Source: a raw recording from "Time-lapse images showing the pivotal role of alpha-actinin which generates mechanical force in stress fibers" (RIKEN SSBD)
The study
The authors compare mouse C2C12 myoblasts expressing an shRNA against all four isoforms of the actin crosslinker alpha-actinin with cells expressing a non-targeting shRNA. The collection contains confocal time-lapse of stress fibers, FRAP of GFP-actin on a stress fiber, and phase-contrast migration movies, so that the two conditions can be compared.

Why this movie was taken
It is one of several control recordings, to be set beside knockdown cells filmed in a similar way. It shows a live C2C12 cell with non-targeting shRNA on a fibronectin-coated dish, 3-8 h after seeding, at 37 °C and 5% CO2. Green is myosin IIA-GFP; magenta is LifeAct-mCherry (filamentous actin, including stress fibers); overlap looks white. Single panel, one laser-scanning confocal plane, so structures above or below it are not seen. 21 frames, 30 s apart, 0 to 10 min; 0.122 µm per pixel, field 117 µm wide. No stimulus or drug is recorded. Each channel has its own fixed contrast, so colour balance does not give relative protein amounts. There is no drift or bleaching correction; gradual dimming or a colour shift is probably photobleaching (inferred). The recording was not selected for an event and may be uneventful.

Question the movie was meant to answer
How, if at all, do myosin IIA and actin in stress fibers change in position or arrangement over 10 min in a control cell?

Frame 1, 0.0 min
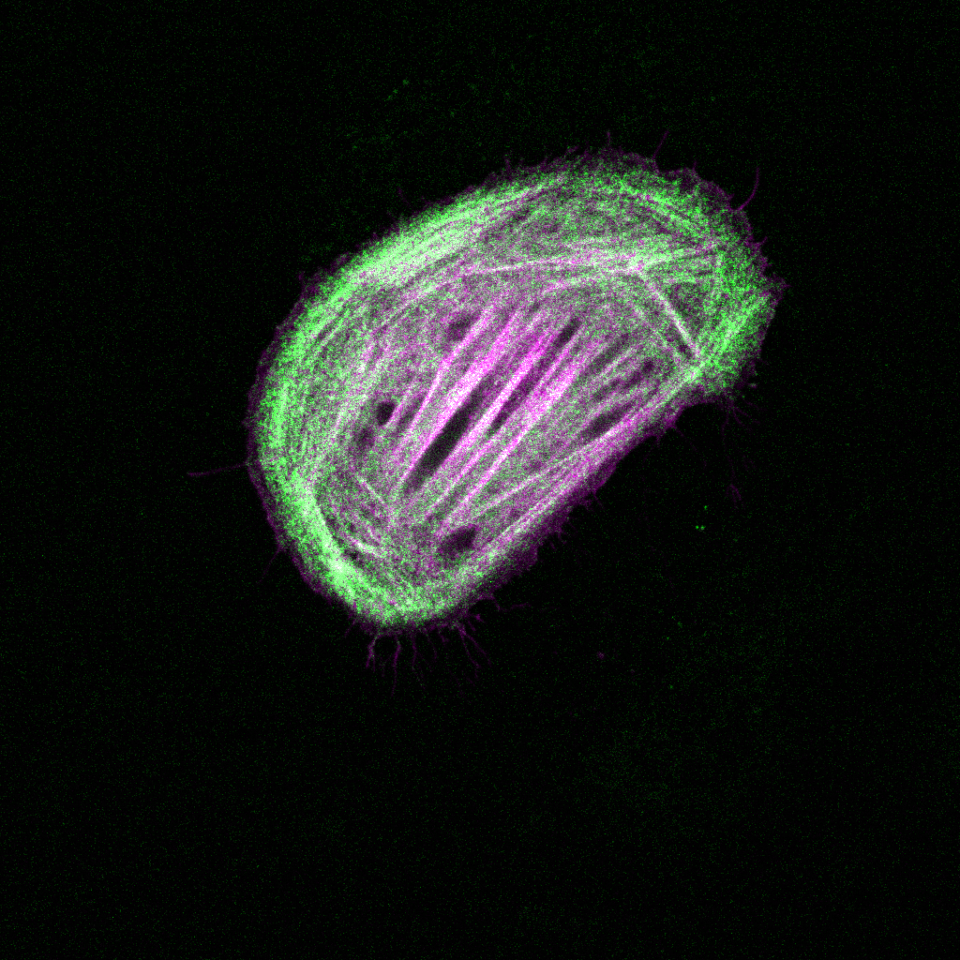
This C2C12 myoblast is spreading on fibronectin and has built a contractile actomyosin network that pulls on the dish through integrin adhesions, which are not labelled here. In such cells, stress fibers are bundles of actin filaments held together by crosslinkers such as alpha-actinin, and bipolar myosin IIA filaments slide the actin to generate tension. In other spreading cells, myosin filaments assemble behind the protruding edge, and the contractile arcs they form with actin flow inward. Because this control keeps its alpha-actinin, the movie asks how much myosin and actin rearrange in 10 min when crosslinking is intact, as the reference for the knockdown.

At the start, the cell is already polarized in organization. Along its broad convex margin, myosin IIA forms a dense band containing edge-parallel actin bundles, probably transverse arcs, behind a thin LifeAct-positive, myosin-poor rim with fine filopodia or retraction fibers. The central cell body carries straight, parallel stress fibers where LifeAct is prominent, with further bundles along the straighter opposite side. A few bundles cross or meet at angles near one end, suggesting a network under tension from several directions. The shape suggests a broad front facing the convex side, but a single frame cannot show protrusion, flow or contraction.

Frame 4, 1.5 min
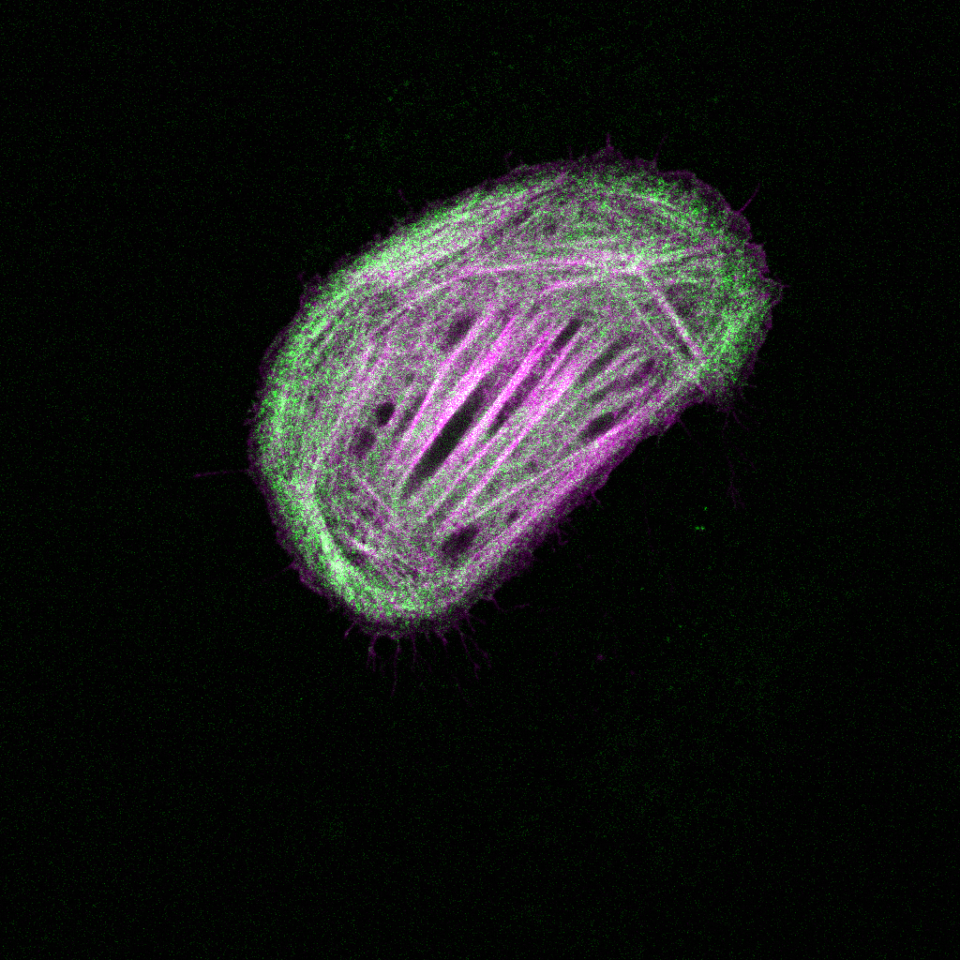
The central stress fibers hold their positions over these 90 s: the same parallel bundles run at the same angle and spacing, and the gaps between them persist. The oblique fiber near one end also still joins the same bundles. This fits tension balanced by adhesions and by intact crosslinking, so that myosin can pull without visibly sliding the bundles, though neither force nor adhesion is measured here.

The edge is livelier. Along the convex margin, the thin LifeAct-rich rim changes its outline locally, and a curved filopodium-like process at one end becomes shorter and straighter, probably through local actin turnover or retraction, without net advance of the cell.

Myosin IIA dims in the peripheral band without moving, but unevenly: the band loses about a quarter of its signal while the cell centre loses about a tenth. Uniform bleaching would dim both alike, so either bleached filaments in the band are replaced more slowly than the central pool, or some band myosin is leaving; the movie does not separate these. The edge-parallel arcs show no clear inward flow yet; at the 0.3 µm/min measured in the lamella of U2OS cells (PMC3726642), their shift would still be under half a micrometre.

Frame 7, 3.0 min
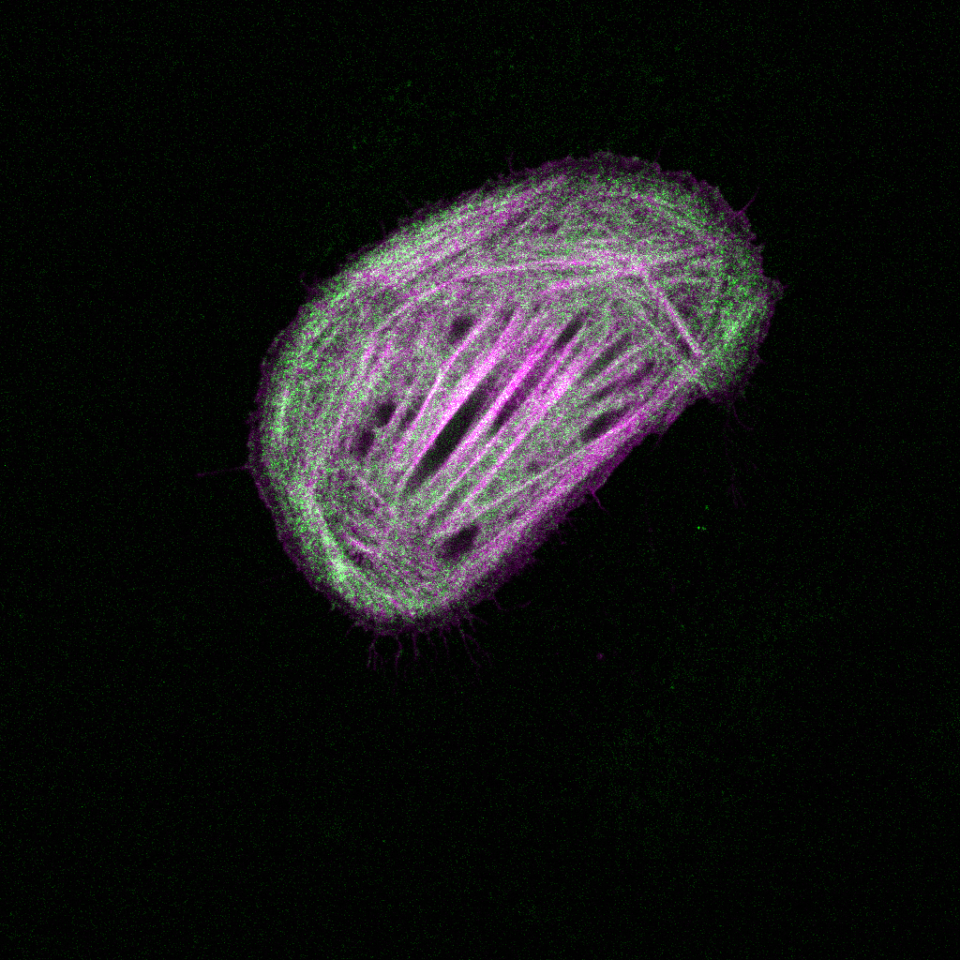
The contractile network is still holding its layout. The central stress fibers keep their spacing and angle, the elongated gaps between them persist, and the long arc and oblique fiber still meet at the same junction. After 3 min, this supports the earlier reading of tension carried without large-scale sliding, although subunit exchange inside a bundle would be invisible here.

The outermost bundle on the convex-margin side of the central set is slightly bent partway along, as it has been since the first frame, bowing by roughly 0.6-0.9 µm. A bend that neither straightens nor grows under tension suggests a side connection pulling on the bundle at that point, where a faint branch seems to meet it.

At the edge, LifeAct-positive protrusions turn over: a spike on the convex margin disappears, while a short one appears on the straighter side. The cell does not advance. The myosin IIA band has lost enough signal that it is now no brighter than the cell centre, while LifeAct in the same band keeps its proportion to the centre. The loss is therefore specific to the myosin signal and not explained by a focus change. The arcs still show no clear inward movement.

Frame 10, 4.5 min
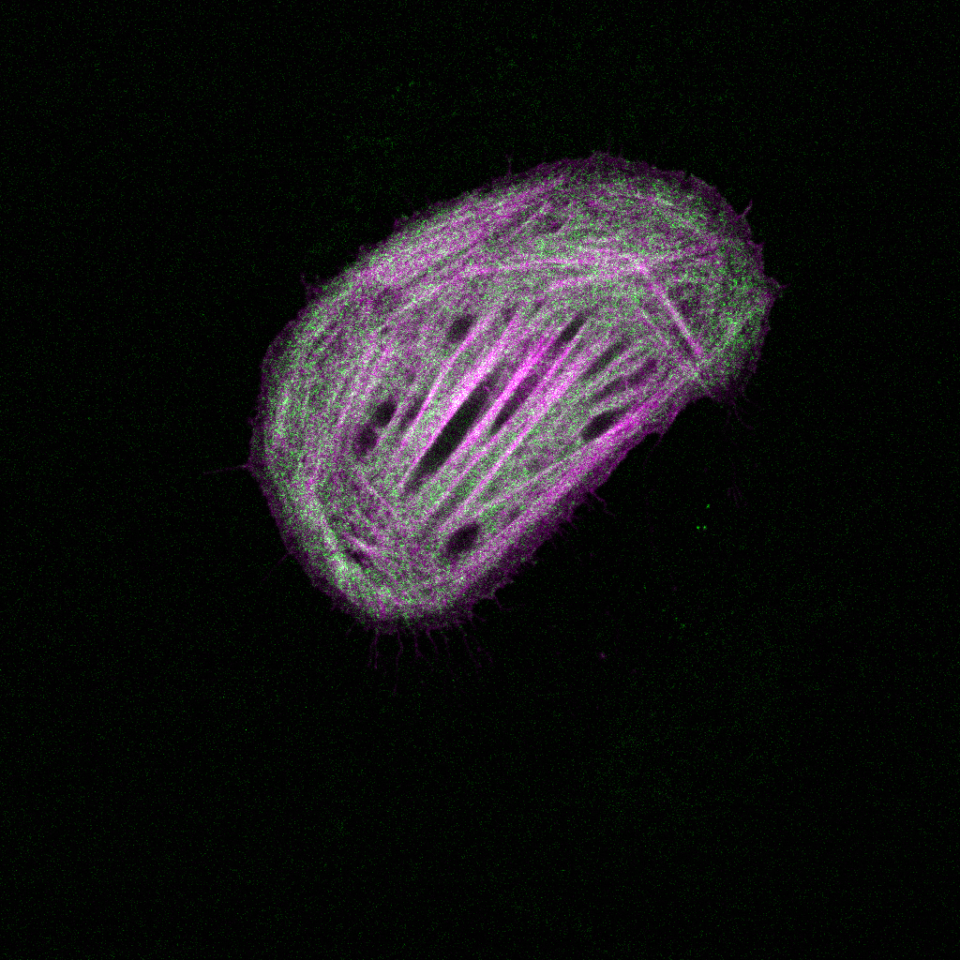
The central network is still in a steady state. The parallel stress fibers keep their spacing and endpoints, and the oblique fiber still meets the long arc at the same junction. The outermost bundle's slight bend persists without growing, so it behaves more like a settled local force balance than a progressive failure of that fiber.

The peripheral arcs now say more. After 4.5 min, flow at the 0.3 µm/min reported in other cells should have carried them more than 1 µm inward, but the long arc and the thick convex band shift by no more than about 0.2 µm. Outer bundles at the cell end away from the oblique fiber, and those along the straighter side, may have started inward by 0.2-0.3 µm, close to the limit of what can be resolved. Flow here is thus much slower than that, although continuous replacement of myosin-rich arcs at the edge could hide some movement.

The thin LifeAct-rich rim keeps remodelling. The long process on the convex margin shortens by about 1.5 µm, while the rim at its base becomes more angular, perhaps because an adhesion holds that point while the neighbouring edge draws in. The outer myosin IIA band has lost over half its signal, against about a fifth in the centre, again more than uniform bleaching would give.

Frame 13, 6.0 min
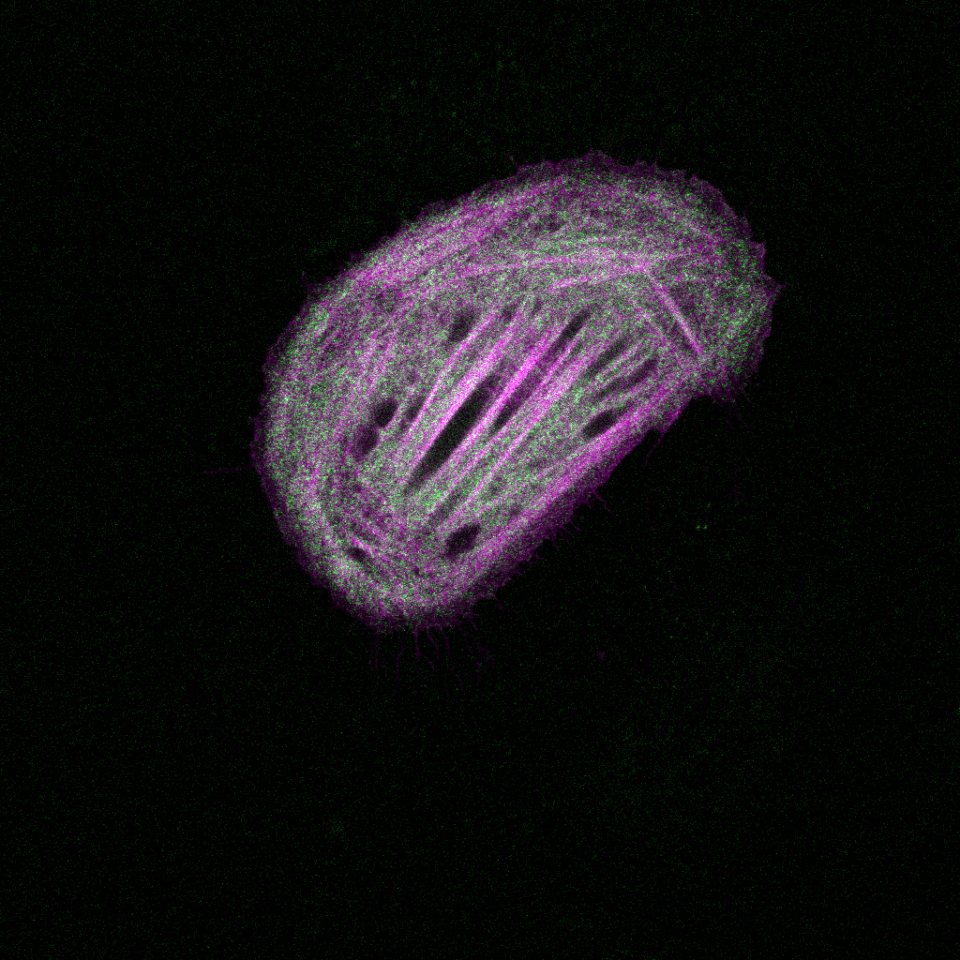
The central stress fibers remain in mechanical steady state, while the cell's margins begin to creep inward. Through 6 min, the central bundles keep their spacing, the slight bend in the outermost one does not grow, and the oblique fiber still meets the long arc at the same junction. The long arc shows no inward displacement, but bundles at the cell end away from the oblique fiber and along the straighter side are now about 0.4-0.5 µm nearer the centre, near 0.1 µm/min. Slow myosin-driven flow or local contraction could both do this. The bundles could also be exchanging actin, myosin and crosslinkers internally without changing the layout.

At the convex margin, the rim has drawn in by roughly half a micrometre, and some short LifeAct-positive spikes disappear. The angular base of the long process becomes smoother while the process itself remains faintly visible, so the neighbouring rim probably reshaped around a point that is still anchored. Beside the central set, the thin actomyosin strand between two gaps has begun to thin, without disturbing the bundles around it. Myosin IIA continues to fade most in the outer band, which is now dimmer than the centre.

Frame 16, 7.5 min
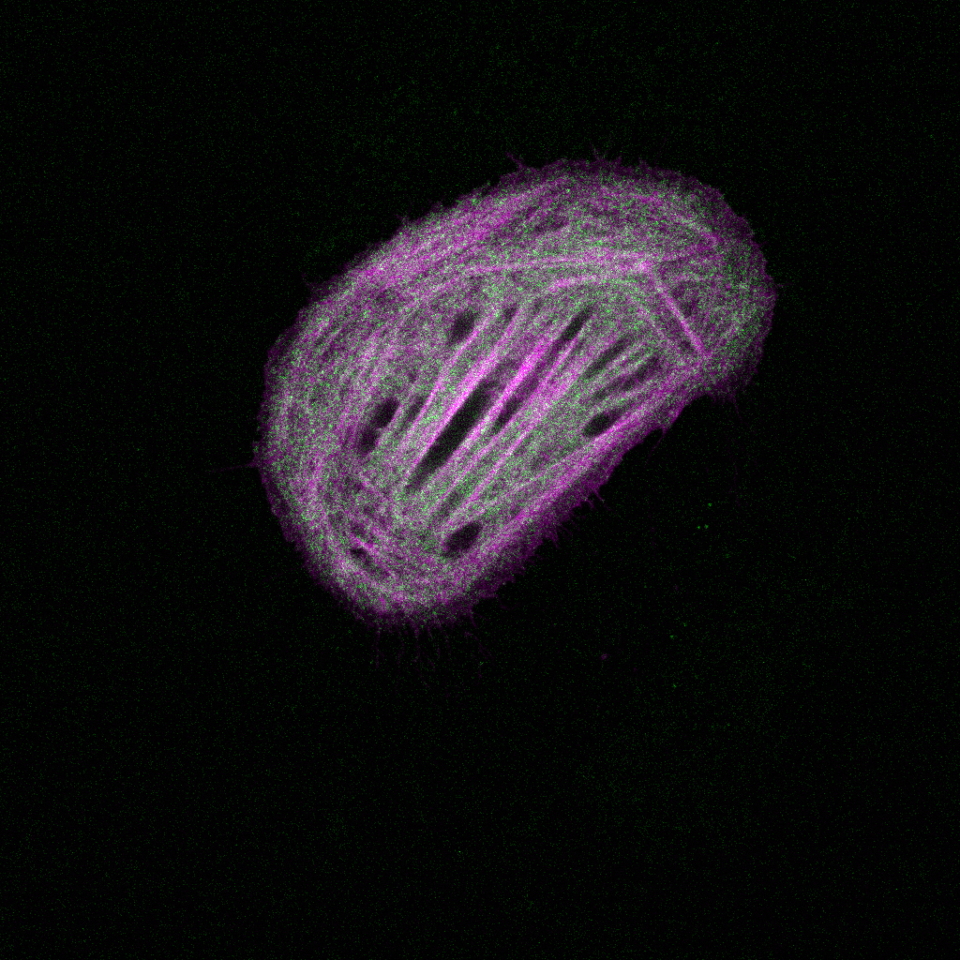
The cell has now drawn parts of its convex margin inward while its central stress fibers stay put. The thin LifeAct-positive rim lies roughly 0.5-1 µm inside its starting outline in many places, more than dish drift accounts for, and its blunt corners become rounder. The withdrawal has built up gradually, probably because local actin assembly no longer keeps pace with retrograde flow or contraction. Short spikes remain or appear outside it and could be retraction fibers or new filopodia. The base of the long process is pointed again where the neighbouring rim has receded, as expected if adhesion there persists.

Inside, the central bundles, the oblique fiber and its junction with the long arc hold their layout. Bundles at the end away from the oblique fiber and along the straighter side follow their edges inward by about 0.5-0.7 µm, so the withdrawal carries some peripheral actin with it but does not reach the central set. One local exception is the thin strand between two gaps beside the central set: it keeps weakening in both LifeAct and myosin and the gaps nearly join, suggesting a small link rearranged or left the focal plane. Myosin IIA shows no clear relocation beyond this.

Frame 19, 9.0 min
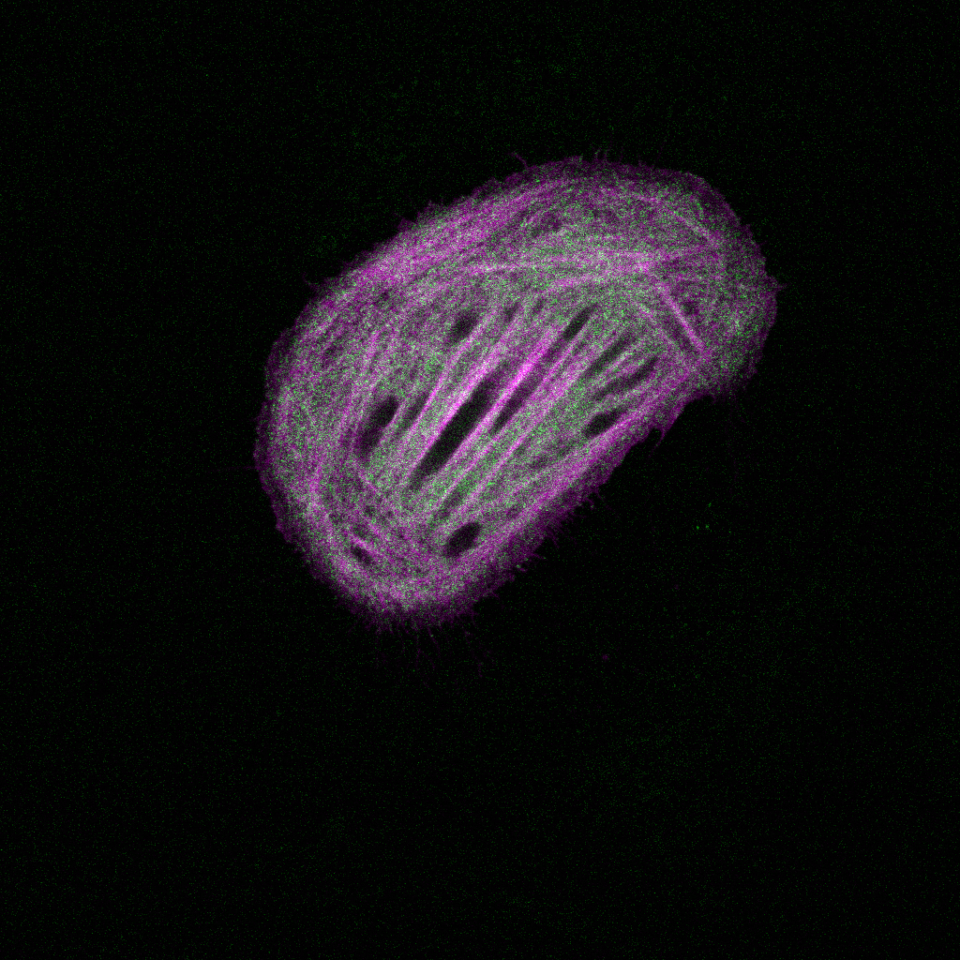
The central stress fibers still carry their tension without sliding: the bundles keep their positions, spacing and slight bend through 9.0 min, and the long arc has not moved inward. With alpha-actinin present, this fits crosslinked bundles holding their geometry while myosin pulls, although the movie does not measure force. The oblique fiber keeps its contrast and angle but now lies about 0.3-0.4 µm closer to the nearby cell end, in both LifeAct and myosin, so tension at its ends may be slightly unequal.

One local rearrangement does progress. The thin strand between two gaps beside the central set is now almost gone, and the gaps form one elongated opening while the neighbouring bundles stay put. Its steady decline over several minutes favours loss or merging of a minor link over a brief focus change.

At the edge, the long process becomes very faint but is still attached, consistent with thinning, bleaching or leaving the plane more than with full retraction. A short process on the straighter side, present since about 4.5 min, persists. At the end away from the oblique fiber, the rim and outer bundles continue inward. Myosin IIA has faded from the outer band far more than from the centre, with no matching gain elsewhere.

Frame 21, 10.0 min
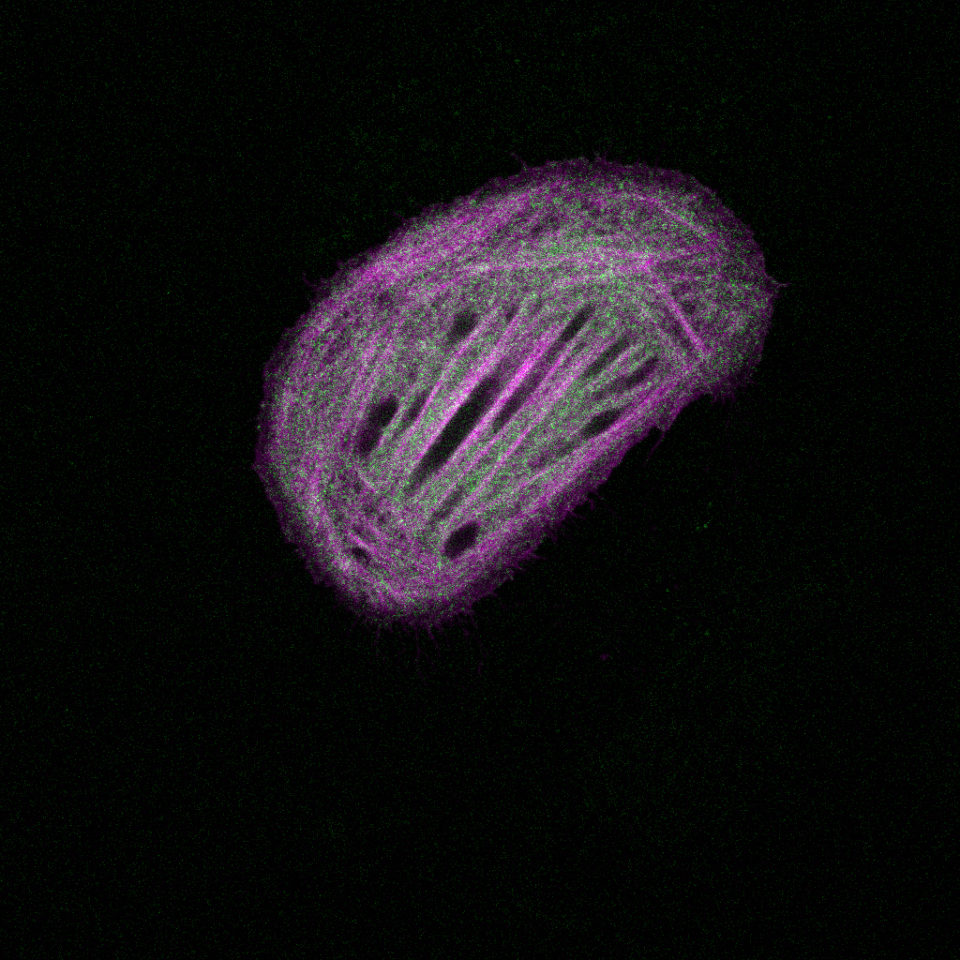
The control cell ends the recording with its central stress fibers essentially where they began and its margin slightly drawn in. The central bundles keep their spacing and angle, with less than about 0.2 µm of sideways shift over 10 min, and the long arc has not moved inward. This fits myosin tension balanced by adhesions and crosslinked actin. Peripheral bundles are less fixed: at the end away from the oblique fiber they have come inward by roughly 0.5-1 µm, and along the straighter side by 0.6-0.9 µm, so slow flow or contraction of order 0.1 µm/min is present at parts of the periphery. Without the knockdown beside it, the movie cannot show that alpha-actinin is what provides the central stability.

The oblique fiber still reaches its junction with the arc. Remodelling remains at the edge: a LifeAct-positive spike at the end beyond the oblique fiber sharpens, and the one on the straighter side lengthens slightly, either as filopodia or as retraction fibers. The long process is barely detectable.

Myosin IIA stays interspersed along the bundles, but the outer band that began as its brightest zone is now dimmer than the centre. The weak, noisy signal could hide the movement of individual filaments.

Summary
In this control myoblast, actin bundles and myosin IIA filaments form a contractile network, probably balanced by fibronectin adhesions (unlabelled) and, as other work suggests, crosslinkers such as alpha-actinin. At 0 min, myosin IIA is densest in a band along the convex margin, behind a LifeAct-rich rim, while straight parallel stress fibers span the centre. Through 10 min, these fibers keep their angle and spacing; one outer bundle is slightly bent from the start and stays so. Between about 5 and 9 min, a thin strand beside the central set weakens and two gaps merge. The periphery is more active. Spikes come and go, the long process shortens and becomes very faint, and the rim draws in gradually by about 0.5-1 µm after allowing for dish drift of about 0.4 µm. Outer bundles at the end away from the oblique fiber and along the straighter side creep inward at up to about 0.1 µm/min. Myosin IIA dims across the cell, most strongly in the outer band.

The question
The movie answers this partly. Central stress fibers clearly change little: relative to the dish they shift sideways by less than about 0.2 µm in 10 min, and the long arc does not move inward. Rearrangement is local: the merged gaps, a 0.3-0.4 µm sideways shift of the oblique fiber toward the nearby cell end, and inward creep of peripheral bundles by 0.5-1 µm at the far end and straighter side. The last is slower than the 0.3 µm/min lamellar flow of U2OS cells (PMC3726642). Myosin IIA is answered less well. It stays along the bundles but loses its enrichment in the outer band; bleaching and noise hide individual filaments. One control cell cannot show that alpha-actinin provides the stability.

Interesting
First, the outer band begins about 1.25 times as bright in myosin IIA as the cell centre and ends at about 0.65, while the same ratio for LifeAct rises slightly. Uniform bleaching or focus loss would not do this, and display saturation at the start hides some of the fall. Stable filaments may bleach without replacement (in U2OS stress fibers, myosin IIA recovers only 37% in about 5 min; PMC13296757) while a mobile pool refreshes the centre, or the band may disassemble. Confidence is high for the loss and low for its cause. Two other 10 min controls show smaller band losses, though in one LifeAct falls too. FRAP and lower-exposure imaging would separate these causes.

Second, the oblique fiber shifts toward the nearby cell end in both actin and myosin while the central bundles stay put, suggesting local tension imbalance. Confidence is moderate for the shift, which is small, and low for the cause. Laser cutting of the fiber would test it.

Third, two actin- and myosin-poor gaps merge while neighbouring bundles hold, suggesting that minor links turn over independently of major fibers. The steady decline of the strand in both channels makes the merger well supported, but not its cause. Z-stacks would exclude focus changes, and brief myosin inhibition would test whether contraction drives it.

